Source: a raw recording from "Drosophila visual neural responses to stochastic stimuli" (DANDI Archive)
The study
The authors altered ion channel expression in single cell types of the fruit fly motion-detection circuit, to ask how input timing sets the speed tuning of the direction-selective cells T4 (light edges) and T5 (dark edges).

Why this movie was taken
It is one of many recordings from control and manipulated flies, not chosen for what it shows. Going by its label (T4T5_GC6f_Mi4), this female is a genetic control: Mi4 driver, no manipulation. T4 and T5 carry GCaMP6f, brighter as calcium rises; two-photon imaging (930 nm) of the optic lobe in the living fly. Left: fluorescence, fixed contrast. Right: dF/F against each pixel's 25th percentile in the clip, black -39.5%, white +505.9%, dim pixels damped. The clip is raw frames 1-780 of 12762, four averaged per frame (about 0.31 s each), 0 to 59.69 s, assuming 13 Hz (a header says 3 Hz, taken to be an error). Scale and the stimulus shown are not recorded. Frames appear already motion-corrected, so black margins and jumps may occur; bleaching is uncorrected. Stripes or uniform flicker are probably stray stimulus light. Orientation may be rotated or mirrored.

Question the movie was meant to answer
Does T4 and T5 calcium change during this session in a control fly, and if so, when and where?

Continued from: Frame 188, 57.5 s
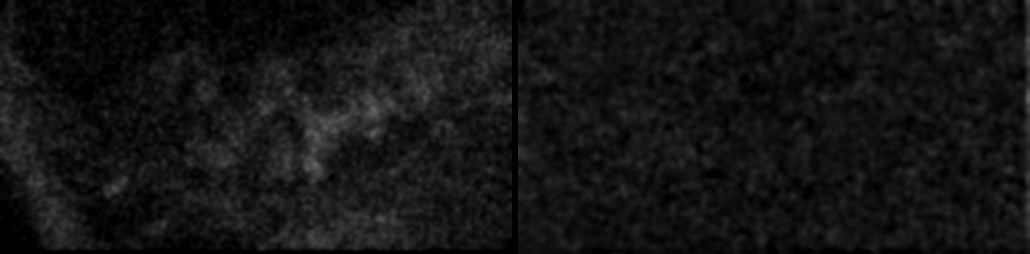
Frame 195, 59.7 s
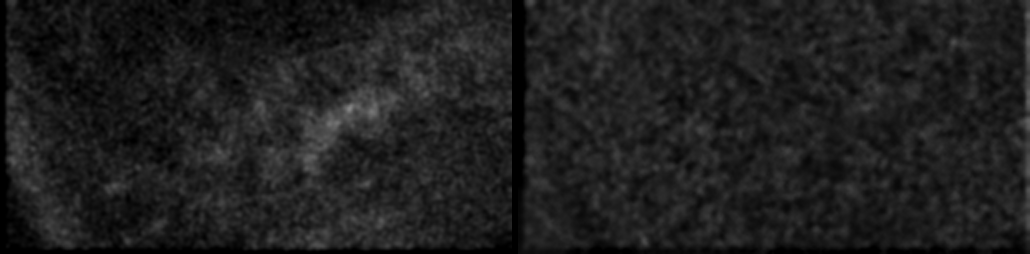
T4/T5 processes end the clip with a weak rise that may be the start of a fifth response, cut off by the end of the recording. A faint patch beside the main neuropil and the core rise at 58.2 s, the core reaching about 40% above local background, and the lower tip follows at 58.8-59.1 s, by about 60%. These exceed the fluctuation of the same tissue in quiet periods several-fold, but they are far smaller than in the main responses. The bent band stays recognisable throughout, and the widening margins show renewed movement, which could add to the change.

From about 57.5 s, dF/F rises almost everywhere, including in nearly unlabelled tissue. This suits returning stray light better than T4/T5 calcium, and rising light also accompanied the first and third responses.

Over the minute, this control fly shows brief, travelling responses at changes of stray light, separated by quiet while the light is steady, whether on or off. The first two ran in one direction across the tissue and the next two in the other. Linking them firmly to edge polarity, direction or speed would still need the stimulus record.

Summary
T4 and T5 dendrites compare differently timed inputs from neighbouring points in visual space. From other work, T4 serves light edges and T5 dark edges, and their axons sort by preferred direction into four lobula plate layers (PMC5582866). GCaMP6f reports their calcium but here cannot by itself separate the two types.

The tissue rested near baseline, apart from a weak, widespread rise peaking near 0.6 s. Four travelling responses followed. The first began near 11.1–11.4 s beside the main band, reached it at 12.6 s, saturated dF/F, moved to its upper extension by 14.2 s and had nearly cleared by 16 s. The second, weaker one (23.1–26.5 s) took the same direction but stopped at the lower part of the band. The third (33.5–36.6 s) and fourth (45.8–48.9 s) ran the other way, from the upper end, along the flank, toward the outer band. Small landmarks stayed almost in place, so calcium, with slight movement added, explains them. A weak rise from 58.2 s may be a fifth, cut off by the end.

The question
Largely answered. T4/T5 calcium changes in four brief episodes, each close to a gradual change in stray light, which rises near 9, 34 and 57.5 s and falls near 21.5 and 46.5 s. Two other control flies show similar light changes at nearby times, so this is probably a common stimulus, perhaps edges that brighten or darken the screen. The cells are quiet while light is steady, on or off. Responses one and three, with rising light, probably involve T4, and two and four, with falling light, T5; this is inferred from stray light, not from identified cells.

The movie cannot say which layers these are or how fast anything moved in visual space. It cannot address speed tuning.

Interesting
1. Activity sweeps one way in the first two responses and the opposite way in the next two. Edges moving in opposite directions over a retinotopic map would explain it. Confidence is high for the reversal, moderate for the cause. Test: edges in known directions and positions, with layers identified.

2. The outer band rises with increasing light (about 3.6-fold and 1.4-fold above background) but not with decreasing light, and the matching band in another control fly does the same. It may hold T4 dendrites in medulla layer 10. Confidence is moderate for the pattern, low for the identity. Test: T4-only and T5-only drivers in the same plane.

3. The core clears with a time constant of about 1 s after the first response but about 0.4 s after the third. Calcium load, lingering drive or preferred direction may differ. Confidence is moderate, since the first peak is saturated. Test: repeat edges of graded contrast and direction, fitting decay in tracked regions, with a calcium-insensitive red marker to measure movement.

